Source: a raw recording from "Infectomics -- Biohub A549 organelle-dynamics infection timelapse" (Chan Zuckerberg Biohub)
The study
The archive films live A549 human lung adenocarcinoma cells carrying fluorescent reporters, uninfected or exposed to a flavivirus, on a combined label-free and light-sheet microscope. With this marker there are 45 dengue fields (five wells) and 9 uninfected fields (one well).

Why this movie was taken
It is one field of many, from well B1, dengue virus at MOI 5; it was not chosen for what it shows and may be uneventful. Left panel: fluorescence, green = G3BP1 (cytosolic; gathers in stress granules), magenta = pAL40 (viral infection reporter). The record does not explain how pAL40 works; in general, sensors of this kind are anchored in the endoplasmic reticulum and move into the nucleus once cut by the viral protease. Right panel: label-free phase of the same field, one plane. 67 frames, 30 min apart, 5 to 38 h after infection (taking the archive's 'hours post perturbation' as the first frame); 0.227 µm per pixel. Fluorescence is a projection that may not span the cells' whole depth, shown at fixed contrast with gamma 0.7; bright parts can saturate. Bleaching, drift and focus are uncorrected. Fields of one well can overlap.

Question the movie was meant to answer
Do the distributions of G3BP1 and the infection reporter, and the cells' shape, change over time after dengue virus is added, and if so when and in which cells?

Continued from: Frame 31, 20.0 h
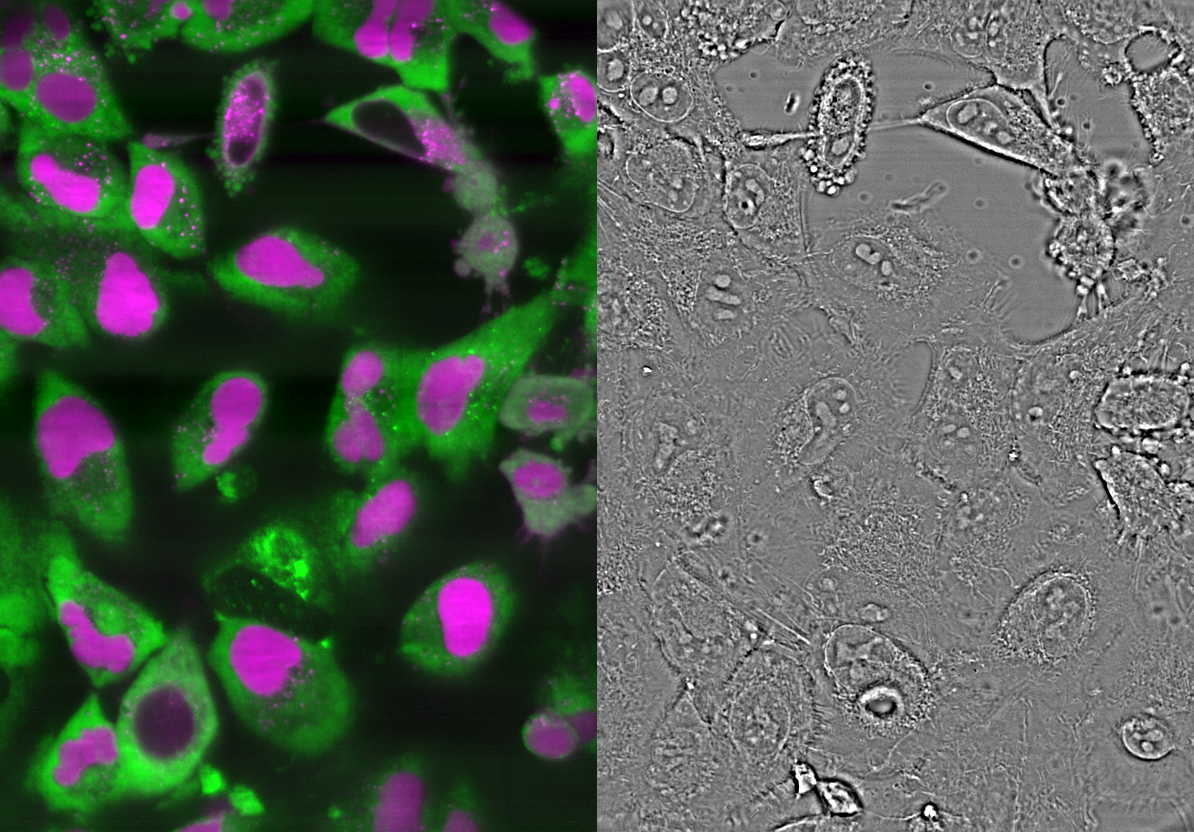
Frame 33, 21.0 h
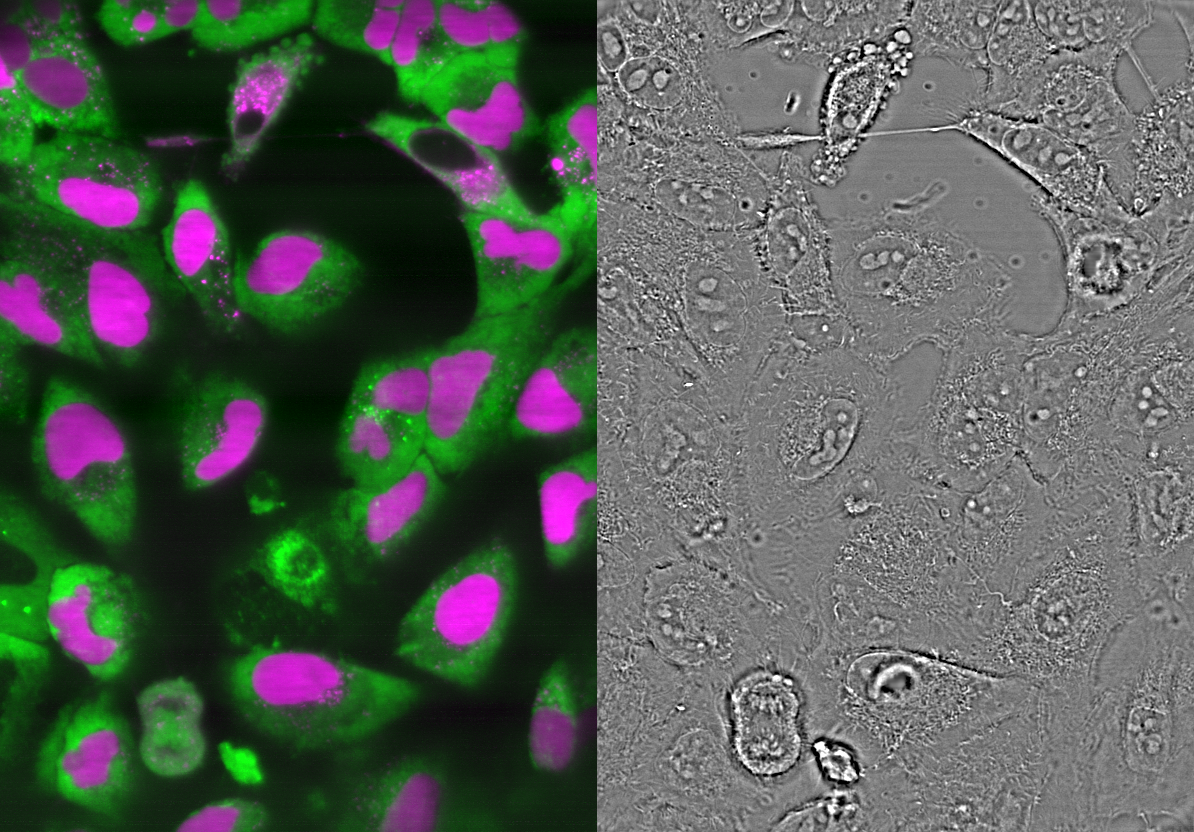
Cells with high nuclear pAL40 complete division and respread, so probable viral protease activity is still compatible with proliferation. The two blebbing bodies at the upper right become flattened daughters with bright nuclei by 20.5 h, which settles that event as mitosis rather than apoptosis. The right-edge daughters also regain strong nuclear signal. The lower-left cell whose nucleus was dim divides too: its nuclear boundary is gone by 20.5 h, and by 21 h it is furrowing between two separated chromosome sets. G3BP1 stays diffuse through that division.

The two neighbouring cells with G3BP1 foci diverge. Specks fade in the right-hand cell, consistent with disassembly, but brighten and multiply around the nuclear lobes of its left neighbour. Such cell-by-cell timing suggests local translational stress rather than a shared medium effect. In the pAL40-poor cell below centre, G3BP1 clumps gather into a ring lying beside, not around, its G3BP1-free nucleus, over granular cytoplasm. The cell stays flat in phase, so condensation around a perinuclear compartment is likelier than collapse of a dying cell, although what the ring encloses is unknown. Both spindle cells' nuclei remain dark.

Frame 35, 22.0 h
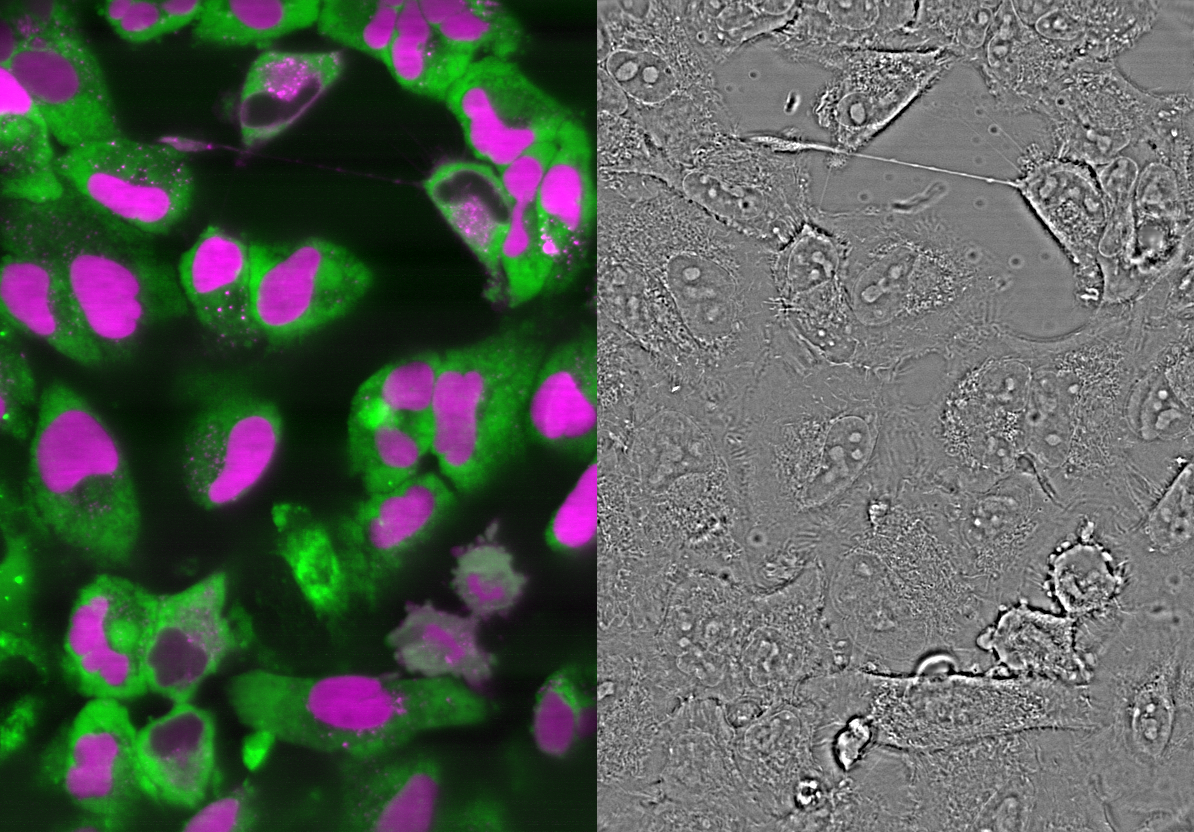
Mitosis now gives an internal test of the reporter: division alone does not load pAL40 into the nucleus. The dim cell at lower left has split into two daughters by 21.5 h. By 22 h both have spread, yet their nuclei stay darker than the reporter-bearing cytoplasm, as expected if most pAL40 is uncleaved and membrane-held. This weakens the trapping explanation raised at 13.5 h. In contrast, the bright cell right of the lower centre rounds up by 21.5 h, spilling pAL40 through its cytoplasm. By 22 h it is two blebbing daughters with nuclear signal returning, consistent with a soluble, importable pool.

In the cell with the lobed nucleus, scattered G3BP1 specks give way to one patch between the lobes, perhaps by granule coalescence or transport. The pAL40-poor cell's ring stretches into an irregular sheath along one side of its nucleus. Nucleoli are still visible there in phase, so the cell looks alive.

The upper spindle cell loses its blebs and spreads. Its partner retracts to the gap margin on a thin tether, and both nuclei remain dark.

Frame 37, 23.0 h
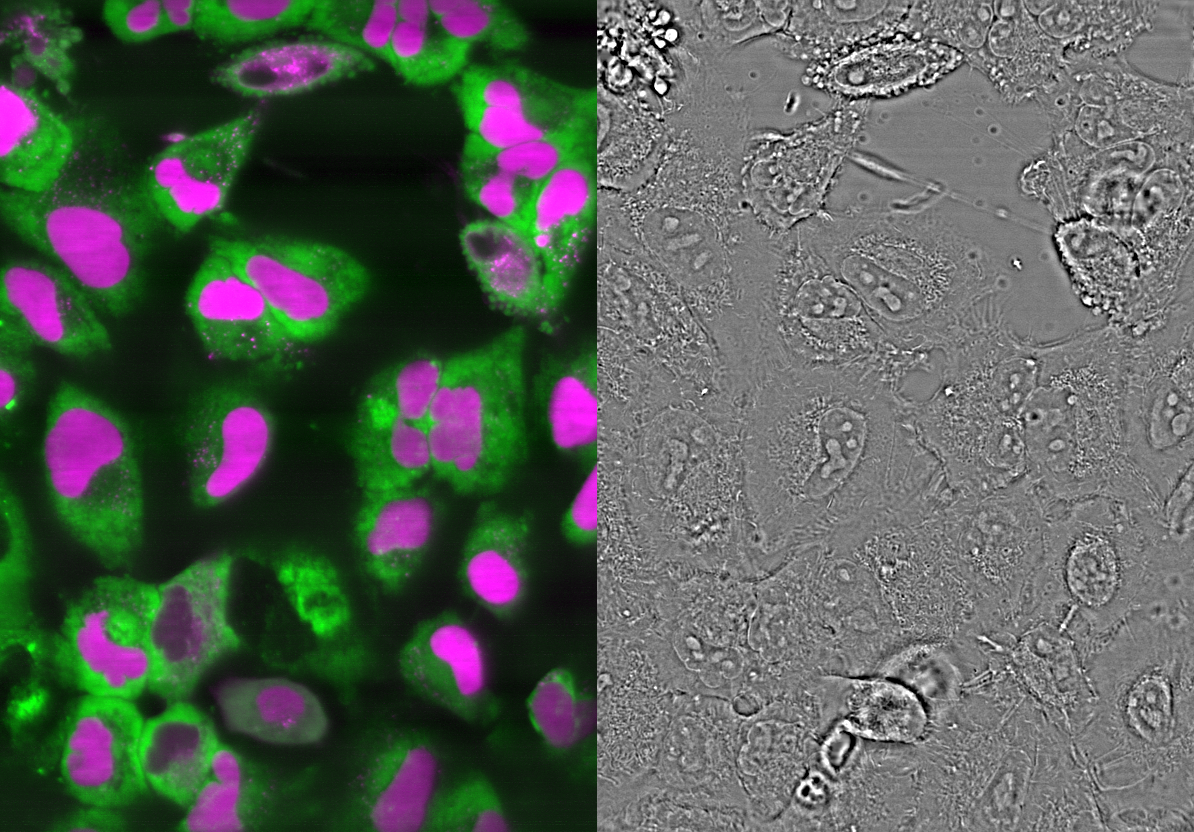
Infected-looking cells keep proliferating, while one cell at the upper-left corner is probably dying. That cell was flat with moderate nuclear pAL40 at 22.0 h. By 22.5 h its G3BP1-filled body has broken up, and by 23.0 h only a cluster of vesicles and dim fragments remains, which fits apoptosis. It is the cell that carried the movie's first candidate stress granules, which had faded by about 20 h. It therefore died with G3BP1 largely diffuse, hours after the foci had gone, and infection is not proven as the cause.

The elongated lower cell rounds into a sphere by 22.5 h, spilling pAL40 through its cytoplasm. By 23.0 h, one body has a re-formed pAL40-positive nucleus and phase shows a second beside it, probably a sister outside the fluorescence volume. The daughters above it respread with intense nuclear pAL40.

The G3BP1 patch between the nuclear lobes shrinks, again suggesting reversible condensation. The partner spindle cell's tether breaks and the cell contracts and blebs. Both spindle nuclei, like the lower-left siblings', stay comparatively dark.

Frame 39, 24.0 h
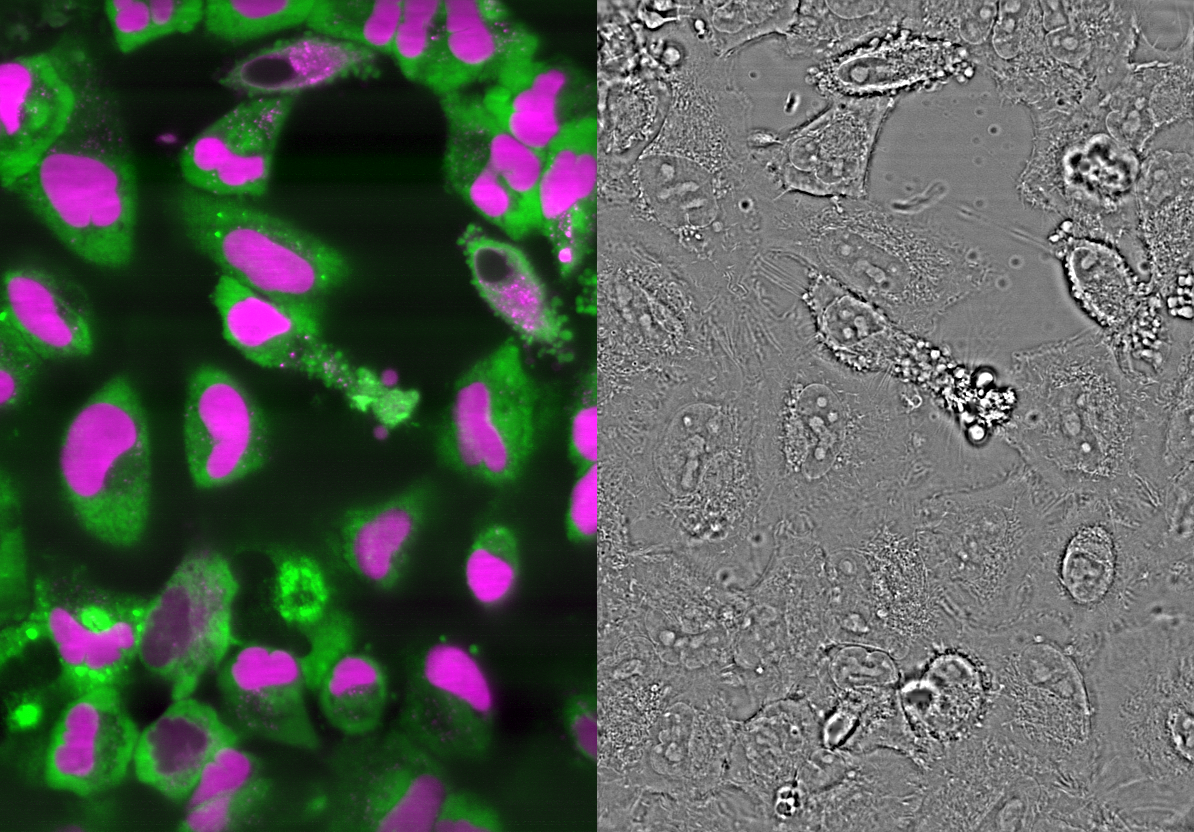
A cell with probable viral protease activity has died, within half an hour. The cell with the lobed nucleus, which had carried G3BP1 foci since 19.5 h, was flat at 23.0 h. By 23.5 h it is a cluster of G3BP1-filled blebs with small round pAL40 bodies, probably nuclear fragments, which fits apoptosis. Its lobing may have been early nuclear damage, and the shrinking G3BP1 patch need not have meant recovery. Its right-hand neighbour, whose foci faded, stays intact, so granule-like condensation does not by itself predict death.

By 24.0 h a beaded trail joins the corpse to the compact pAL40-bright cell above. That cell may be gripping or engulfing it, or retracting while attached. The cell beside it gains a few small G3BP1 foci, and brighter patches surround the crescent nucleus at lower left: both are candidate stress granules.

The missing lower sister now shows nuclear pAL40, confirming that division. Both spindle nuclei stay dark.

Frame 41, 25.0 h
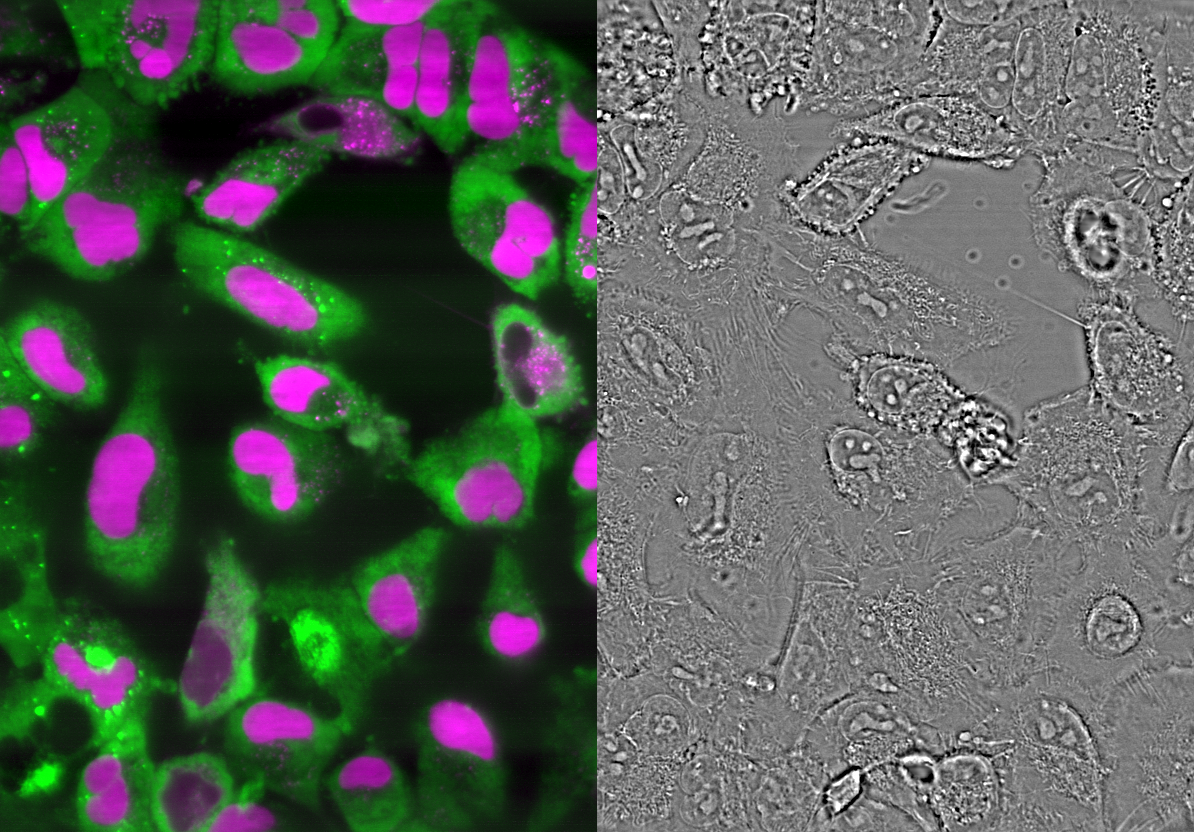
The apoptotic-looking cell is now being dismantled while its neighbours close in. Its round pAL40 bodies drop from two to one to none by 25.0 h, its blebs collapse into a granular clump and its G3BP1 fades, fitting membrane rupture and leakage. The compact pAL40-bright cell draws in its beaded trail and lies against the corpse, with a rounded, darker compartment indenting its nucleus. An engulfed fragment is possible, but no uptake is visible. On the other side, the intact right-hand neighbour extends toward the corpse as its nuclear pAL40 dims; flattening could explain this without export.

Candidate stress granules increase modestly in the cell above. The G3BP1 patch in the crescent nucleus's concavity persists, more like a stable aggregate than fast-cycling granules. In the pAL40-poor cell, the ring compacts beside a well-outlined, G3BP1-free nucleus while the surrounding cytoplasm spreads, as expected of a living cell with a long-lived perinuclear condensate.

The right-hand spindle cell loses its blebs and respreads. Both spindle nuclei stay dark, and no new mitosis is evident.

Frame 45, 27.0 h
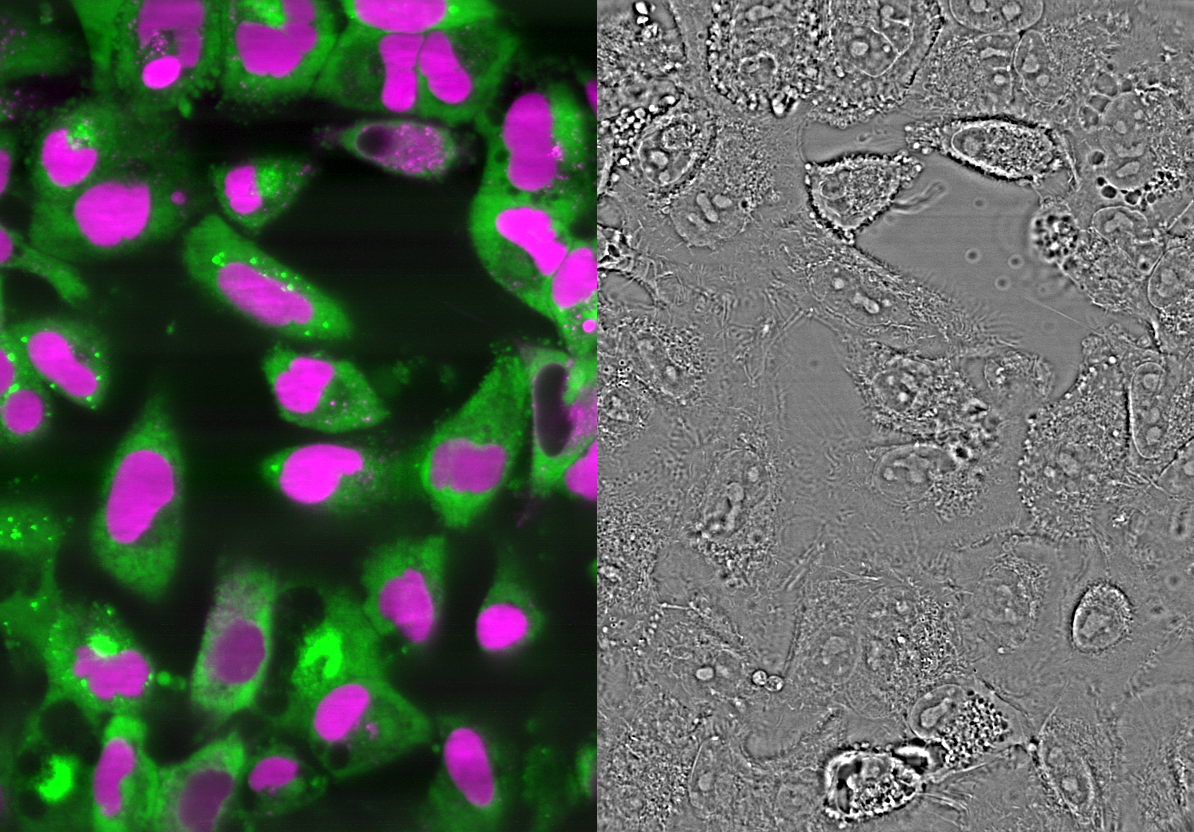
G3BP1 is reorganising in several cells with probable viral protease activity. In the cell above centre, foci enlarge and brighten to about 26 h, then persist, fitting stress-granule coalescence under lasting translational stress. The compact cell at the upper gap margin instead builds one juxtanuclear patch by 26.0 h, pressed into its nucleus, and similar patches brighten in two cells above and to its left. In other work G3BP1 binds dengue RNA, so a perinuclear replication region is possible; locally thicker cytoplasm is another explanation. The pAL40-poor cell's ring opens into a crescent.

The central corpse breaks down to scattered vesicles. Its right-hand neighbour swings away along the gap, weakening the idea that it was closing in; the compact cell respreads, still without visible engulfment.

Both spindle nuclei stay dark, but nuclear pAL40 may be rising modestly in the dim lower-left siblings, suggesting later cleavage. No clear mitosis appears, extending the lull; chance or viral slowing could explain it.

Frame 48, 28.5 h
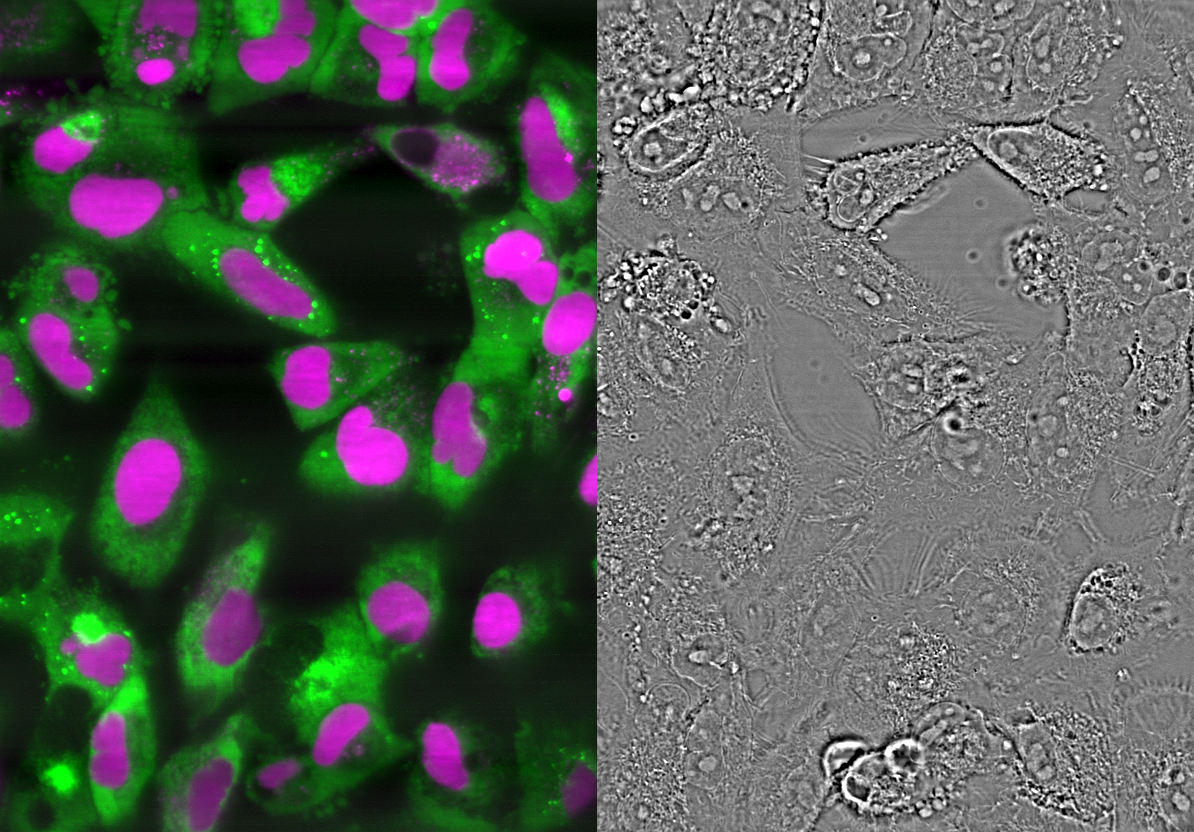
Stress-granule assembly probably switches on abruptly in a second cell with strong nuclear pAL40. The cell on the right gap margin keeps G3BP1 diffuse until 27.5 h. By 28.0 h many small foci stud its cytoplasm, and by 28.5 h they are fewer, consistent with coalescence or partial disassembly. Its lower neighbour reaches it at about the same time but stays diffuse, so translational stress looks cell-autonomous. The cell above centre keeps its foci, a more sustained response, and the compact cell right of centre carries only one or two.

The dim lower-left sibling nearest centre keeps gaining nuclear pAL40, now clearly above its cytoplasm and nearly twice its level at 24 h, without a new division. That fits late onset of cleavage in a cell whose infection had lagged.

The compact cell at the upper gap margin elongates toward the upper spindle cell as its juxtanuclear G3BP1 patch becomes broader and granular, still compatible with a crowded perinuclear region. The pAL40-poor cell's crescent loosens into a mottled area, arguing against a fixed aggregate.

An elongated cell crawls in from the left, then contracts and blebs by 28.5 h; its nucleus persists, so death is unproven. The partner spindle cell leaves the field with its nucleus dark; the upper one's stays dark too. No clear mitosis appears.

